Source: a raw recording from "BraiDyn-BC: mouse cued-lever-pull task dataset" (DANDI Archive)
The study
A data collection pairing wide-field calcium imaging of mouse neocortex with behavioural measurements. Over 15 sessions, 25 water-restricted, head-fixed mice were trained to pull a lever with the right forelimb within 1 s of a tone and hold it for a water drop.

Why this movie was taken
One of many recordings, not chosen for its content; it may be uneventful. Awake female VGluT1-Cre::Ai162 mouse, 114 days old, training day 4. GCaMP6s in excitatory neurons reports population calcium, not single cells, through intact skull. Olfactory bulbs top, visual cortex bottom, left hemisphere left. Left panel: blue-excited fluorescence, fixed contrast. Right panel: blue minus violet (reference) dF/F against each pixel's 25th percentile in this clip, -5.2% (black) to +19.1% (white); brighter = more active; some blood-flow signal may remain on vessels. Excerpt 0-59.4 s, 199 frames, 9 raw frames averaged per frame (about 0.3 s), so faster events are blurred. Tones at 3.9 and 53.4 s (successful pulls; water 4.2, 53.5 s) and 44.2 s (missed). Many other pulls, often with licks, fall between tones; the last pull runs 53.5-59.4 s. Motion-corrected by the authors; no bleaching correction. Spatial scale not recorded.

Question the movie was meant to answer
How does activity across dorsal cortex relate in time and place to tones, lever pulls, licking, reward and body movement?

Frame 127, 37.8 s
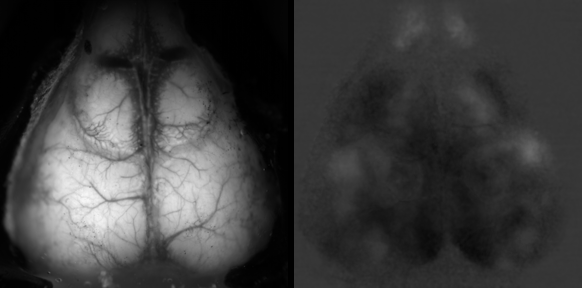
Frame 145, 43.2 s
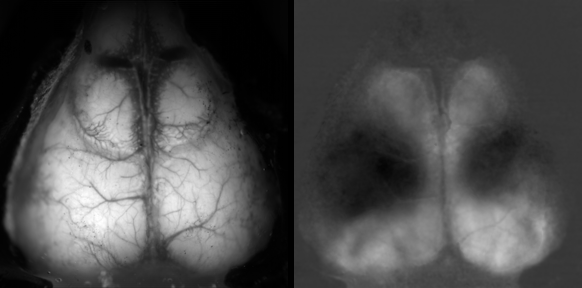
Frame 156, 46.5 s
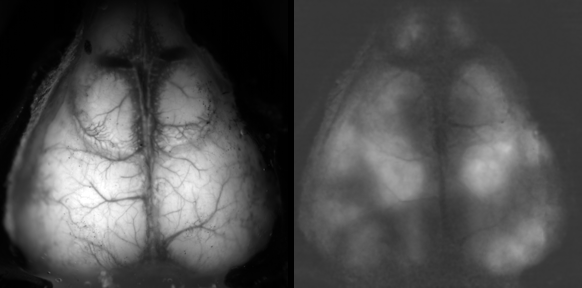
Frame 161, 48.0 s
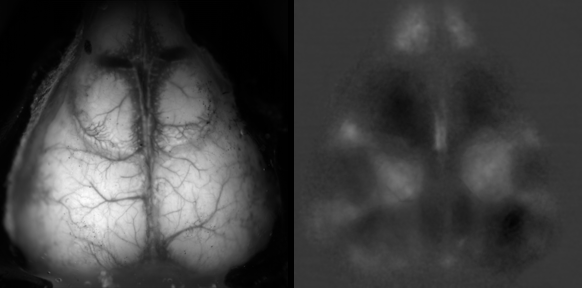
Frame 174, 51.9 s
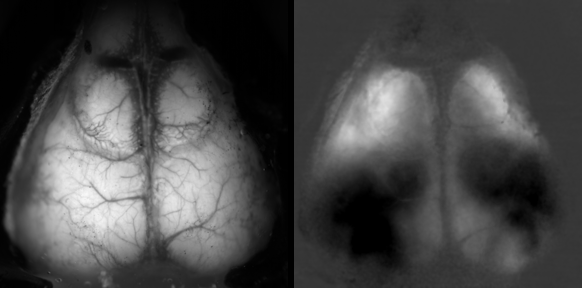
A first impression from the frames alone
The missed tone fell in the visual phase of the cycle, while both successful tones fell in later phases. Seen: just before the miss (44.2 s) visual and medial cortex are strong and limb cortex is low. Before the first success (3.9 s) the cortex was in the frontal/mouth phase, and before the second (53.4 s) it had already passed to limb activation. The late pull at 45.6 s came once the visual burst had fallen. Inference: the phase of a spontaneous cycle may gate whether a tone can produce a quick pull. With three tones this is only a hypothesis, and frequent self-initiated pulls could make successes by chance.

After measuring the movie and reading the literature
Visual-cortex burst at missed tone is likely coincidence
In this clip the mouse's visual cortex was unusually active when it ignored one tone and not just before the two tones it answered, but across five clips only one of three missed tones followed such a burst and two answered tones did too, so these clips give no evidence that this brain state decides the response.

The first reader saw something real. In the 0.6 s before the missed tone at 44.2 s, visual cortex was at the 97th percentile of its activity in the clip and retrosplenial cortex at the 98th, with limb cortex at the 25th. Before the first success visual cortex was at the 21st and frontal at the 99th; before the second, limb was at the 90th. The rise is bilateral, starts before the tone and appears in raw fluorescence, so blood-flow subtraction and display scaling did not make it. A one-minute excerpt with 3 of the session's 60 trials could, however, create the apparent link with outcome.

The decisive test, many trials with movement and arousal as covariates, cannot be run here. The smaller tests give no support. Only 1 of 3 misses across five task clips followed high visual activity; the other two were at the 43rd and 8th percentiles. Of 12 answered tones, 2 followed it (99th and 88th), with pulls about 0.1 and 0.2 s after the tone, one of them too brief for water. Overall visual activity did not separate misses (AUC 0.53, p 0.47). Before 45 self-initiated pulls it was no lower than at matched moments. 'Cycle' is also too strong: visual activity has no clear rhythm in this movie.

Some measurements lean the other way. Visual-minus-frontal/limb balance favours the idea weakly (AUC up to 0.72, p 0.15), low limb and mouth activity tended to precede misses, not significantly, and in this mouse the day-5 miss resembles the pre-miss map, though the day-5 hit resembles it equally. Both counterexamples with fast pulls come from another mouse.

I also tested whether successes are merely chance pulls, since the mice pull often. They mostly are not: 11 of 12 answered tones were answered within 0.3 s, against 5 of 23 tone-free waits (p 0.003). Before the second success here limb cortex rose by 14.7% and licking occurred ahead of the tone, so that limb 'phase' is probably movement (inferred); only 2 of 8 hits look like this.

What drove the visual burst and what caused the miss remain untested. The source passages read do not compare pre-tone activity by outcome. The general idea is in print: a preprint, of which only the abstract was available, reports that the phase of a spontaneous rotational cortical mode at the cue predicts lever pulling, and self-initiated pulls prefer certain slow phases. Published work also links misses to global engagement and finds no effect of ongoing activity on visual detection. These three misses neither test that preprint nor add to it.

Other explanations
1. Visual phase gates cued pulling (about 6%). For: 1 of 3 misses. Against: 2 of 3 misses without a burst, 2 of 12 answered tones with one. Also 45 self-initiated pulls show no avoidance of high visual activity (mean percentile 39.5, matched no-pull 37.9; 6 pulls at or above the 85th, about 3 expected).
2. A different state variable, such as engagement or low arousal, contributes to misses (about 20%). For: movement 0.5 of session average over 42-46 s, no pull since 39.1 s; low limb/mouth activity tends to precede misses (AUC 0.25-0.31, not significant). Against: the 3.9 s hit also followed low movement (0.3). Pupil and face video not available; untested.
3. Successes are chance self-initiated pulls (under 10% as a general account). Against: 11 of 12 answers within 0.3 s. It may hold for single trials, e.g. day 5 at 41.4 s with latency about 0.0 s. For this movie alone only 2 independent tone-free waits exist, too few to judge.
4. Tone-evoked visual response: at most the last frame, since the rise began about 1.2 s before the tone. A hit in rec_16130858 had a cortex-wide burst in its tone frame, visual 33%, so a visual peak at the tone is not specific to misses.
5. Eye opening, eye movement or stray light drives the burst: untested (task in darkness, excitation shielded).
6. Blood-flow, motion or display artefact (under 5%): the burst is bilateral, area-shaped and present in raw fluorescence.

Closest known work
Nearest opened: PMC13738511 / PMC13746218 (two versions of one preprint; abstract only). In mice, the phase of a spontaneous rotational mode of cortex-wide calcium, identified at rest, at a randomly timed cue predicts whether the animal pulls the lever. Same general hypothesis and kind of data. Whether it uses this dataset, and which areas mark the unfavourable phase, the abstract does not say. All that would be new here is naming a visual/retrosplenial state as unfavourable, which these clips do not support. The preprint's own rotational-mode analysis was not repeated, so nothing here contradicts it.
PMC9671502 (opened, passages): self-initiated lever pulls occur at narrow phases of slow widefield calcium activity; uncued, no misses.
PMC7758730 (opened, passages): misses follow more global 3-6 Hz power in visual and auditory tasks; 0.3 s frames cannot resolve that band.
PMC6510533 (opened, passages): ongoing bilateral activity did not affect visual detection behaviour.
PMC10241512, PMC11016285 (search abstracts only): pre-stimulus state, arousal and uninstructed movement relate to performance.

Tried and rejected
- My first account, chance successes, failed its latency test; overlapping-instant fractions (56% in this movie) overstated it, since only 2 independent waits underlie a comparable count.
- Windows of 1-4 frames and six state measures: none separates misses in the proposed direction (best AUC 0.75, p 0.12, uncorrected).
- Pre-miss map as template, same mouse: day-5 miss r=0.59, day-5 hit r=0.59; hits at 3.9 and 53.4 s r=-0.01 and -0.40, day-12 hit 0.25. Matching maps recur just before uncued pulls, e.g. 30.3 s (r 0.61, pull 0.1 s later) and day-12 26.1 s (r 0.80, 0.1 s).
- Positive control: limb activity is higher after than before 40 of 45 self-initiated pulls. It shows the traces detect a strong movement effect, not that a small gating effect would be detected.
- Limits: regions hand-placed; events rounded to 0.1 s; the miss at 44.9 s in rec_16130858 was followed by a pull at about 1.1 s, close to the 1 s limit; trials come from three mice and are pooled. Averaging 0.3 s blurs phase and mixes tone with pre-tone in the tone frame, which I excluded. Percentile baselines and region scores are relative to each one-minute excerpt. The excerpt holds only 3 of 60 trials, so the excerpt alone could produce the apparent association.

